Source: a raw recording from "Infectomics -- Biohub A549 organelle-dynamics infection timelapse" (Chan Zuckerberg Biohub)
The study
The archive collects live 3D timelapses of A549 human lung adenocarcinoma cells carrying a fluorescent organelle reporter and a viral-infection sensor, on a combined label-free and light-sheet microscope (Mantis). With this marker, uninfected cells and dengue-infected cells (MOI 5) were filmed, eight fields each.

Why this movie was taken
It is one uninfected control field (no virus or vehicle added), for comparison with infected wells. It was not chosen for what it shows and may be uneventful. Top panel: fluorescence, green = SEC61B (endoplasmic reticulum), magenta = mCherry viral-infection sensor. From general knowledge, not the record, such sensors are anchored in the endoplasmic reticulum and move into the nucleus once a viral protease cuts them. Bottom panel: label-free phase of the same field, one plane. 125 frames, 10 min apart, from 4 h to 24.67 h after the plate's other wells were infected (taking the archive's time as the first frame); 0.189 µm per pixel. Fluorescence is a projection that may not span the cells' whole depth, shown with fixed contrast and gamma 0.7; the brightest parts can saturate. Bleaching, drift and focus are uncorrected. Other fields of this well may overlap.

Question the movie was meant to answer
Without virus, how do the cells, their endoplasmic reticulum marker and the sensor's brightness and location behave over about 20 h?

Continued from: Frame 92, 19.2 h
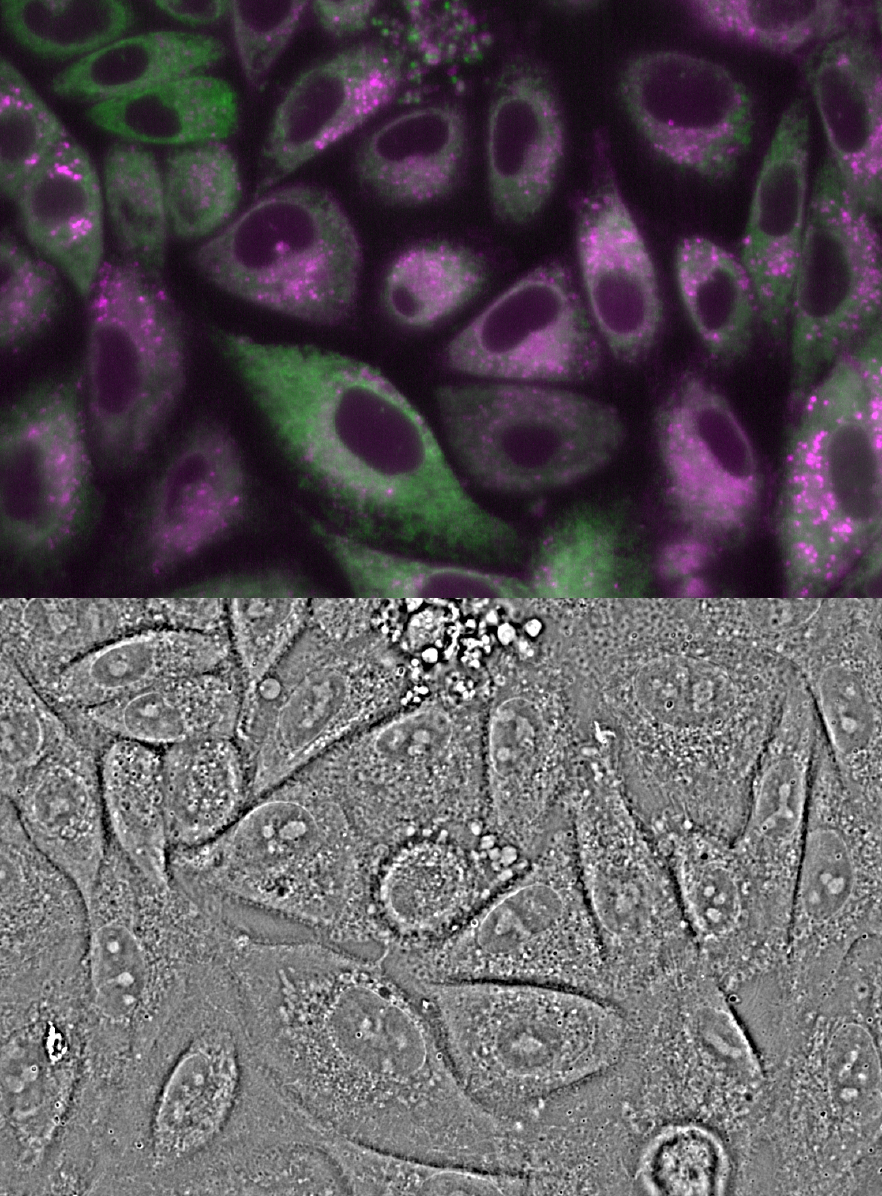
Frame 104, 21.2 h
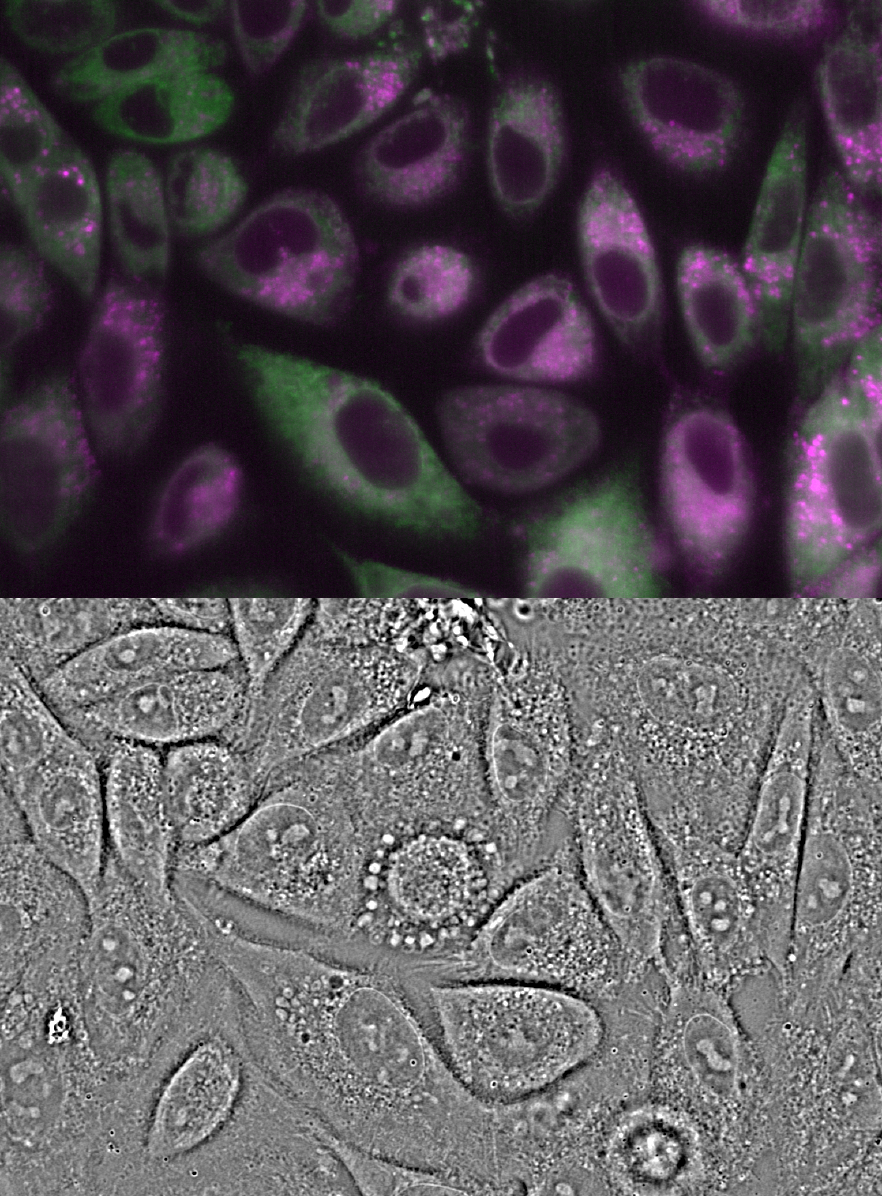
The central contracted cell is still blebbing around its whole margin but is not taking itself apart. Its ring of blebs persists through 21.2 h around a compact body that keeps its ER, seven hours or more after it contracted. Such blebs probably form where contractile cortex lets go of membrane. Its nuclear profile comes and goes, hidden at 20.5 h and visible again at 21.2 h, as expected if ER and cytoplasm heaped over the nucleus move in and out of the imaged depth. A prolonged stressed or detaching state fits better than mitosis or rapid apoptosis.

The lower corpse loses nearly all its sensor signal by about 20.5 h while its refractile ball persists, probably through membrane leakage or movement out of focus. The SEC61B-rich neighbour moves up beside it, bringing its nucleus into view.

The polarizing right-hand daughter shortens its tip, so its extension was not maintained. The bottom-left cell is again a compact oval; its re-spreading did not last.

The intranuclear sensor spot now joins a notch filled from the perinuclear cluster, supporting infolding. No nucleus shows sustained sensor gain, and no new division is evident.

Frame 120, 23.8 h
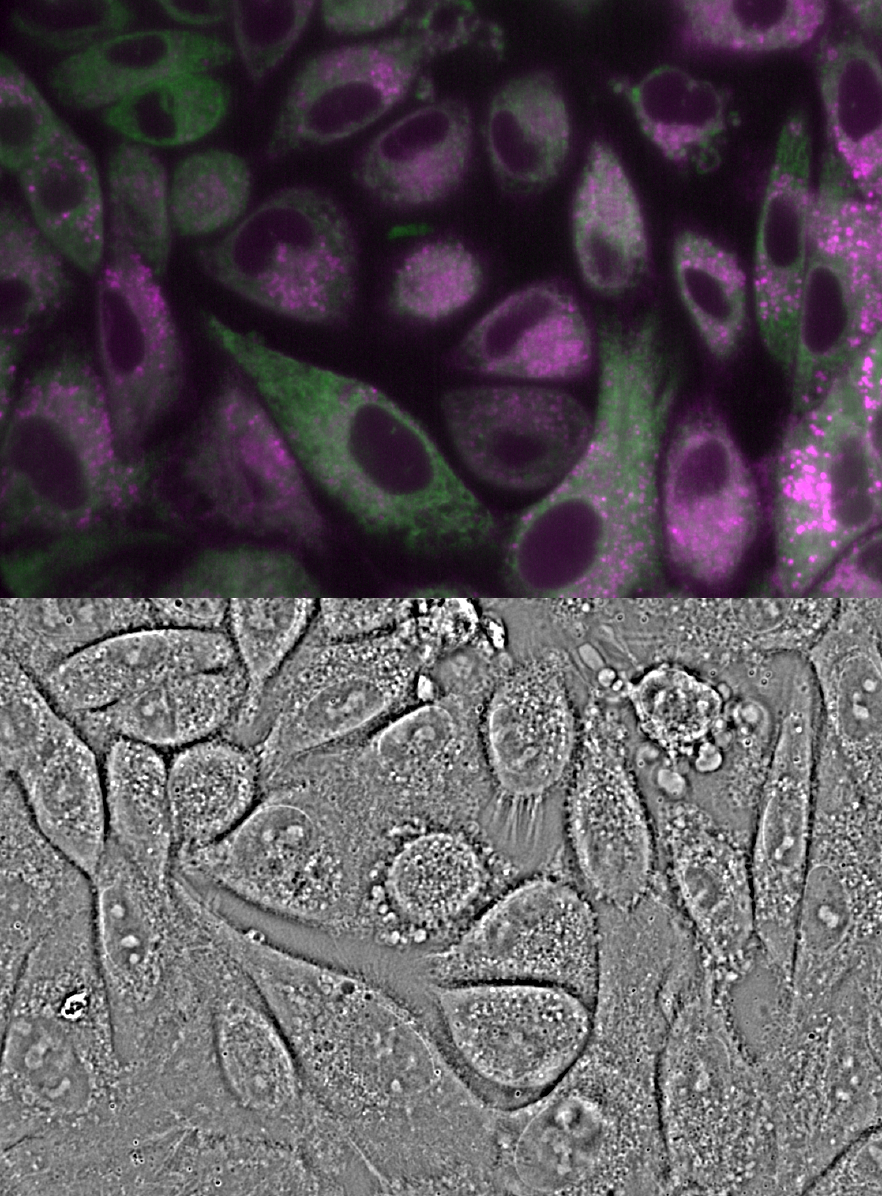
A third uninfected cell dies, again probably by apoptosis. The large upper-right cell is still flat at 23.5 h; by 23.7 h it has contracted and begun to bleb, and at 23.8 h large blebs surround it while sensor remains outside its dark, lobed nucleus. Collapse within ten minutes matches the earlier deaths, and no nuclear sensor gain came first.

The SEC61B-rich lower cell moves fully into view and from about 22.5 h sends a broad, ER-filled extension up between its neighbours. The old corpse fades from phase as this cell's body comes to occupy its place; displacement, engulfment or breakdown could each explain that. The bottom-left cell re-spreads once more, while the upper-middle cell narrows and leaves retraction fibres.

The central rounded cell's nuclear profile is hidden at 21.8 and 22.5 h, reappears at 22.8 h, and is gone again from about 23.5 h. This coming and going favours ER lying over the nucleus in a thickened cell over envelope breakdown, and no division follows. Nuclei elsewhere stay darker than their cytoplasm, at about half its sensor level.

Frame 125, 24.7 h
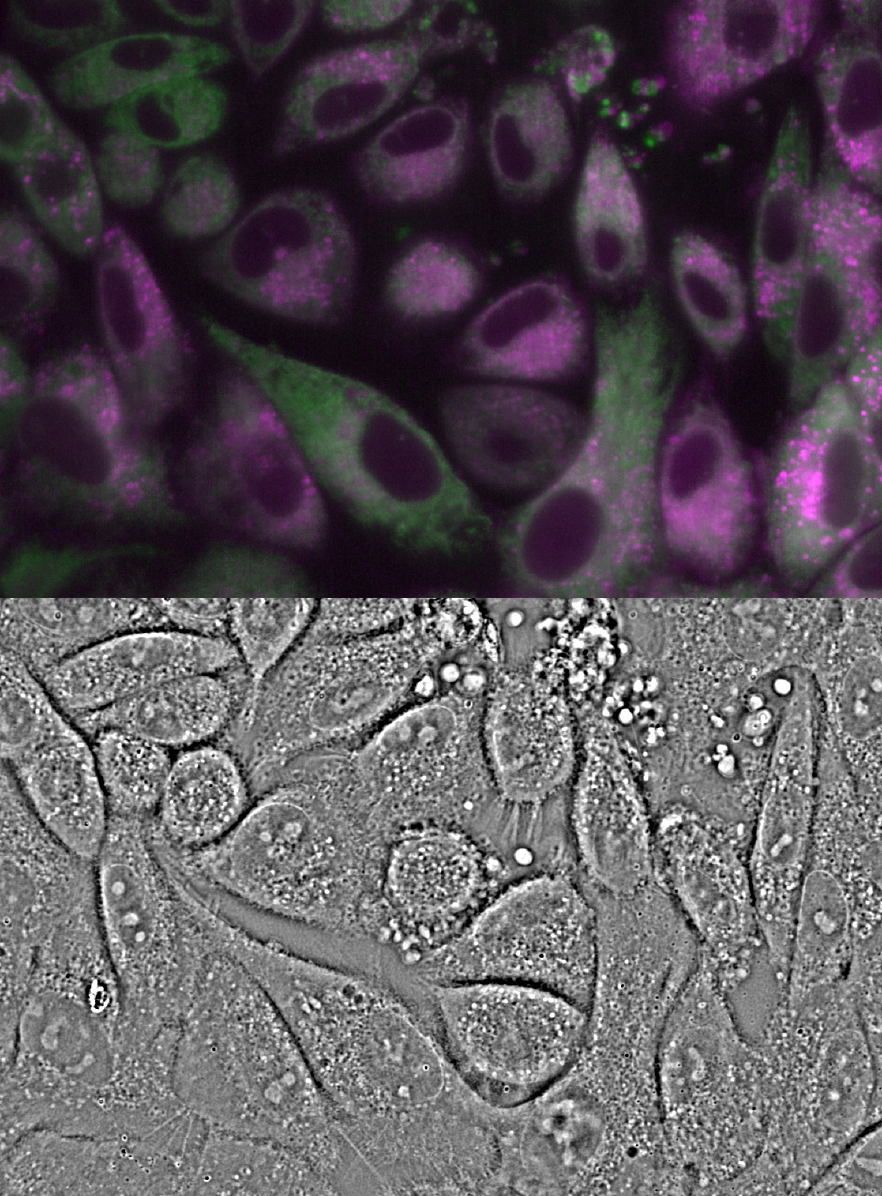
The third dying cell completes its breakup, and the sheet starts to reclaim its place. Its blebbed body splits into a loose cluster of refractile fragments by 24.2 h, and these scatter by 24.7 h. SEC61B and sensor lie in separate pieces, as in the second death, strengthening the case for apoptosis. The sensor-rich neighbour at the top edge broadens toward the vacated area, probably because lost contact frees its edge to protrude.

At the upper left, a tapered cell draws into a compact ball between 24.2 and 24.5 h beside its already rounded neighbour. These are the two daughters of the division at about 15.2–15.3 h, which never flattened fully. Another mitosis only nine hours later is unlikely, so partial detachment or crowding explains their shape better, and overlying ER probably hides their nuclei. The bottom-left cell flattens again and its nucleus reappears, while the central blebbing cell ends unresolved, neither divided nor fragmented.

Over 20 h without virus, cells divided and some died, but SEC61B still marks ER and the sensor stays mainly cytoplasmic, with no sustained nuclear gain. Retraction, blebbing or death alone therefore cannot indicate infection.

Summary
These A549 cells keep a living sheet by dividing, re-spreading and filling gaps, while SEC61B marks the ER throughout. A bare gap of roughly 450 µm² at 4.0 h is nearly closed by 8.0 h. In mitosis the nuclear envelope breaks down and ER clears from the presumed spindle region. ER then rims the daughter nuclei, and the cells re-adhere, sometimes with sisters hours out of step. At least eight divisions were visible: one near 4.5 h, five between 9.3 and 10.5 h, and two near 15.0–15.3 h; others at the frame edges (about 11.7, 13.8 and 14.5 h) are only partly seen.

Three cells later collapsed into blebs within about ten minutes each and then fragmented, probably by apoptosis, starting around 17.3, 18.0 and 23.7 h. Neighbours then moved toward the vacated space, probably because lost contact freed their edges to protrude. Other cells retracted and re-spread, and one central cell contracted from about 13.5 h without dividing or fragmenting by the end. By 24.7 h many cells are more compact, with gaps between them. SEC61B is dimmer, and the sensor signal is less punctate than at 4.0 h.

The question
The movie answers this partly: clearly for location, poorly for brightness. Without virus, the sensor stayed mainly cytoplasmic: the typical nucleus held about 0.4–0.55 of the sensor level around it from 4.0 to 24.7 h, with no trend. That haze exceeds what SEC61B shows over the same nuclei, falls in mitotic centres and returns in daughters, so it may be a small soluble mCherry pool; overlying light contributes. No sensor entered nuclei visibly before the deaths. Rounded cells without a visible nucleus, including the central cell at 24.7 h, cannot be scored. In a dengue-infected field of the same plate, the same ratio rises from about 0.5 to 0.9 by 8.2 h and above 1 by about 10–14 h, so the stable ratio here is informative.

SEC61B kept its ER pattern but lost about 60% of its mean brightness, and the sensor about a quarter. SEC61B fell by a similar or larger amount in every other field examined, infected or not, and in one shared step at 6.3 h in most. Bleaching or illumination is therefore likelier than a change in these cells, and brightness should not be read as expression.

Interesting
1. Sensor puncta lose about 40% of their contrast against the surrounding signal over 20 h, and a neighbouring control field does the same; SEC61B texture falls only about 20%. Puncta may disperse, turn over or dilute through division, and focus may add to it. The change is fairly certain; its cause is not. LysoTracker or LAMP1 co-imaging, full-depth stacks and sparse-exposure controls would separate these.

2. The clear divisions end by 15.3 h, and the deaths begin around 17.3 h, alongside compaction and the central cell's prolonged blebbing. Crowding, nutrient depletion or light damage could contribute, but the timing may be chance: another control field shows what look like newly divided cells at 17.2 h. Comparing unilluminated fields, refreshed medium and a caspase reporter would test this; ROCK inhibition would test whether contractility sustains the blebbing.

3. Some nuclei carry SEC61B strands or notches beside sensor clusters, and one strand vanished at envelope breakdown (10.0 h). These are probably envelope infoldings, perhaps shaped by centrosomal forces. Confidence is moderate for infolding, low for cause. They could make cytoplasmic sensor look nuclear. Lamin and centrosome labels with 3D stacks, plus microtubule disruption, would test both.

